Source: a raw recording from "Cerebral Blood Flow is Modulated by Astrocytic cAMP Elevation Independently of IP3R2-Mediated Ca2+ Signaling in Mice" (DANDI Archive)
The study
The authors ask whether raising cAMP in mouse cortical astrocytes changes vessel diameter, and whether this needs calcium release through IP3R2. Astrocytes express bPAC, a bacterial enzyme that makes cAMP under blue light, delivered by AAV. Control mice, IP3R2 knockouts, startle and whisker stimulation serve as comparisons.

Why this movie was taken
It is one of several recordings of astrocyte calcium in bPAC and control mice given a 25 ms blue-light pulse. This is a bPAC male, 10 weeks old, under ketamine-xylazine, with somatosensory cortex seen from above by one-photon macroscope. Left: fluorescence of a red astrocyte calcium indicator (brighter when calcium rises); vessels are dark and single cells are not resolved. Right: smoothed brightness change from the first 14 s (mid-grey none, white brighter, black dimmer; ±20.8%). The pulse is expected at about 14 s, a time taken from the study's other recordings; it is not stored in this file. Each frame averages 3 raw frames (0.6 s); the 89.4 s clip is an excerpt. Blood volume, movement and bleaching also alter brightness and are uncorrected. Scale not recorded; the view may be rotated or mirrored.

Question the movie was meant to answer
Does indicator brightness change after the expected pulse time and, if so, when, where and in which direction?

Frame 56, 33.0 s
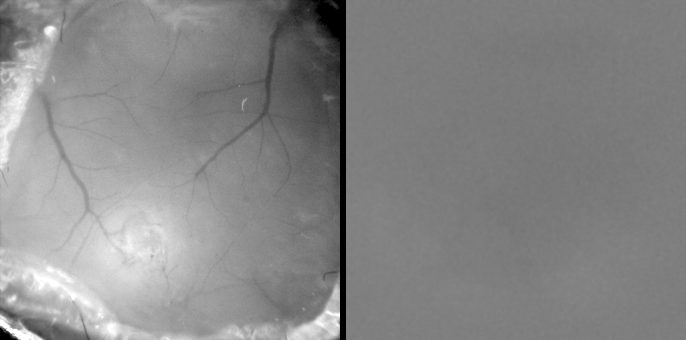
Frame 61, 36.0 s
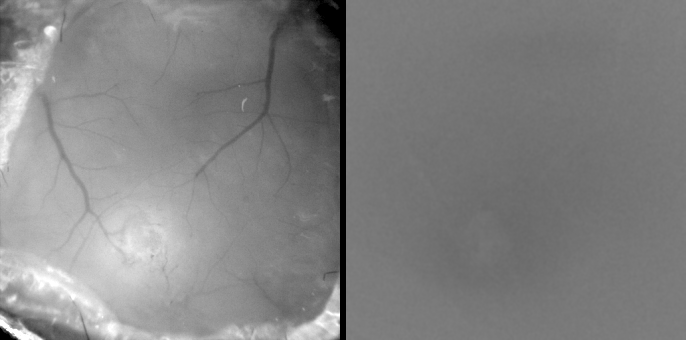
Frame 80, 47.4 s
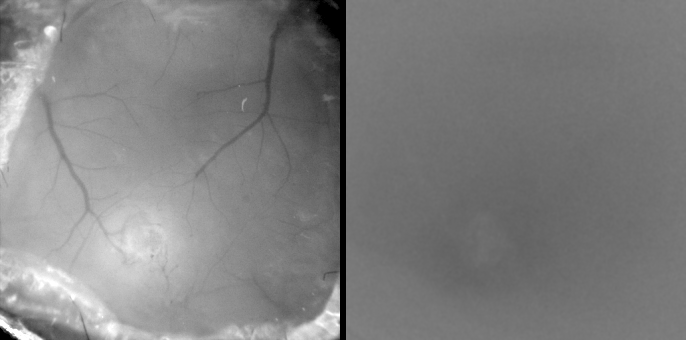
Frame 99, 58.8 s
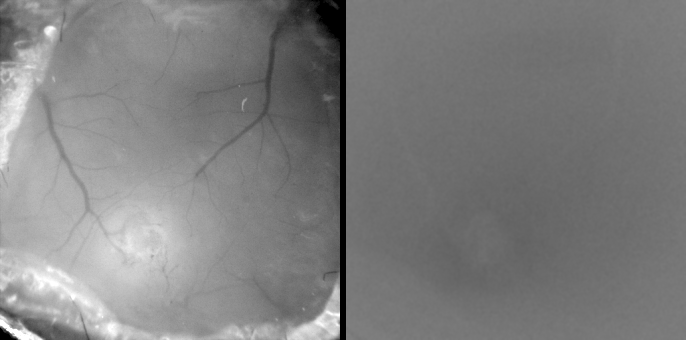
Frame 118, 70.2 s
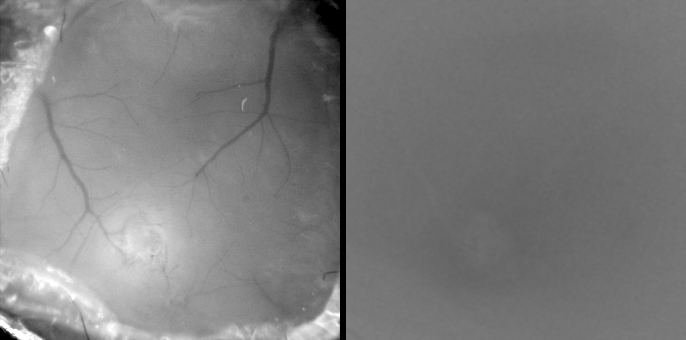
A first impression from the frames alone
The transient is followed by a long undershoot that largely repeats the map of the rise. Seen: brightness passes through baseline near 33 s without pausing. It reaches about 3% below in the ring by 36 s and about 4% by 40-42 s, with the patch's centre relatively spared, and does not rebound by 89.4 s. According to the notes, control mice are only about 1% down near 40 s, so the early ring dip exceeds drift. The ring-surround difference then shrinks from about 1.7% to 1%, suggesting slow recovery under bleaching. Inference: astrocytes may hold calcium below rest after strong release (partly empty stores, active pumps, less responsive IP3 receptors), which would mean a brief cAMP pulse leaves them in an altered state for most of a minute. A local increase in capillary blood, or faster bleaching or reversible dimming of indicator that was calcium-bound and bright, could give the same map.

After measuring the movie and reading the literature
Lasting dimming follows the light-evoked astrocyte calcium surge
After a flash that makes astrocytes produce cAMP, their calcium-indicator signal rises and then stays a few percent below its starting level to the end of the clip, most where it had risen most, in all four movies from three bPAC mice and in neither of two control movies, but extra blood in the tissue could cause this as easily as low calcium.

What cannot be settled comes first: these movies have no haemoglobin channel, no inert red protein and no second pulse during the dip. Whether astrocyte calcium itself falls below rest is untested.

What is seen is solid. A 25 ms blue pulse makes bPAC-expressing astrocytes produce cAMP. In this mouse the red signal rises, peaks near 22.8 s, passes through baseline at about 32-33 s and keeps going. The ring round the mottled patch is 3.8% down at 40-42 s and 4.1% at the end. The same sequence occurs in 4 of 4 bPAC movies from three mice, and in 0 of 2 control movies, which only fade slowly (1.1-1.3% at 42-50 s).

The dip is deepest where the rise was largest. The broad correlation of -0.97 overstates this, because another mouse's rise predicts the dip almost as well. The fine structure is specific: -0.92 with its own rise, about -0.3 with other mice, near zero for control dips, and own-map matches in 4 of 4 movies. Removing display-clipped pixels changes little.

The claimed slow recovery is weaker. The difference between strong and weak responders narrows in 4 of 4 movies, and the deficit shrinks after subtracting control drift. With each movie's own pre-pulse drift, it shrinks in only 2 of 4, and not in this one.

For cause, ordinary bleaching of bright indicator is 37-66 times too small and lateral movement is negligible. Two serious accounts remain. More tissue blood would absorb light; the study's title says astrocyte cAMP changes blood flow, and inert GFP dims with stimuli for this reason (PMC12119086). Alternatively, calcium is held low after release, for which depleted stores, pumps and receptor inhibition were proposed after ChR2 stimulation (PMC12440239). The own-mouse fine map favours something in the responding cells, but dilation driven by bPAC could copy it. Two large vessels do not widen, but small vessels are not visible. The weakest responder has the proportionally largest dip (0.220 against 0.126-0.159), which speaks against a simple function of calcium. I put blood at 45%, low calcium at about a third, reversible indicator effects at 15%.

Projection and processing: the excerpt starts 51 s into the recording, baseline is its first 14 s, three raw frames are averaged and the right panel is smoothed. Averaging cannot create a dip in one group only. Baseline choice and uncorrected bleaching do set the late size and apparent recovery; widefield summing over depth mixes blood and indicator and is why the cause stays open.

The source paper could not be opened. Left as new is the lasting, finely mapped dip after a bPAC pulse, as a case of a known kind.

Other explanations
1. Calcium below rest (part-empty stores, active pumps, less responsive IP3 receptors, PKA): about 33%. For: own-mouse fine-structure match 4 of 4, starts as the surge ends, absent in 2 of 2 controls. Against: dip/rise differs between mice (0.126-0.220); no calcium-specific test exists in these data.
2. Reversible dark state, pH or cAMP effect on the indicator: about 15%. It would follow the response map. The indicator is not named; no step follows the pulse in 2 of 2 controls, which argues only against direct blue-light switching. It need not recover within the clip.
3. Faster bleaching of bright indicator: about 4% alone. Extra light equals 1.0-3.5 s of baseline; at the control rate of 0.031%/s this predicts 0.03-0.11%, 37-66 times too small (clipping of up to 5% of bright pixel-frames makes the exposure slightly low). The calculation assumes bleaching in proportion to emission.
4. Ordinary drift: cannot be the whole cause. Controls lose about 1.1-1.3% at 42-50 s and 2.3% at 80-90 s. The late deficit depends on the drift model.
5. Lateral movement: under 2%; at most 0.04 px in bPAC movies. Axial shift not measured.
6. Shared optics or display: real for the broad map match (other-mouse rises give r -0.68 to -0.91 on broad maps), but not for the fine match or for the control difference.

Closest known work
Nearest: PMC12119086 (opened in passages). Same: stimulus-linked fall in apparent fluorescence from blood, shown with calcium-insensitive GFP. Differs: neurons, no bPAC, no preceding astrocyte surge. Left as new: a dip lasting to the end of the clip after a bPAC-evoked astrocyte signal, with the mouse's own fine map of the rise.
PMC12440239 (opened): astrocyte calcium in slices rises then falls with ChR2; IP3R inhibition, pumps and ER depletion proposed; blood flow rises in vivo. Differs: no lasting sub-baseline phase in the passages read.
PMC11177117 (opened in passages): red-indicator widefield with haemoglobin channels; correction compensates for darkening when haemoglobin rises. Method only.
PMC6181368 (opened in passages): haemodynamics confound red indicators less than green; tempers the blood account.
PMC8451082 (opened in passages): Gi-receptor or Gi-DREADD falls in astrocyte baseline calcium in some studies; different pathway.
PMC4468581 (opened in passages): ChR2 astrocytes raise flow 22-35%, then baseline; no calcium dip in passages.
PMC5544736 (opened in passages): bPAC with red cAMP sensor in cells; no astrocyte dip in passages.
PMC10487464 (opened in passages): Opto-Gq astrocytes and vessels; no dip in passages.
PMC13355343 (opened in passages): cAMP-calcium crosstalk in olfactory-bulb astrocytes; no dip in passages.

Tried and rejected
Recovery under bleaching: not robust. With own pre-pulse drift it vanishes in both Ca17 recordings (027 -2.50 to -2.68, 026 -4.03 to -4.04) and holds in 018 and 016. That baseline is short, and the same linear extrapolation overshoots in controls (+1.57 and +0.76 at 80-90 s), so neither drift model is safe; the narrowing between strong and weak responders is the better evidence.
Broad map correlation: largely generic across mice. In 018 the flip/shift null even beats the true broad map (-0.879 against -0.788), so it was replaced by the fine-structure test.
Vessel width: no change in large vessels; thin or over-bright segments gave unstable fits and were not interpreted. Some thin segments in 018 read 2-4% wider during the dip, which would favour dilation but is within that fit instability.
Vessel contrast falls a few percent in bPAC movies but similarly in control 038.
Baseline ratio 027/026 (0.85, lowest in the ring, r -0.76 with the rise): could be carry-over or bleaching; recording order unknown.
A first script failed on a print format, rerun as a check.

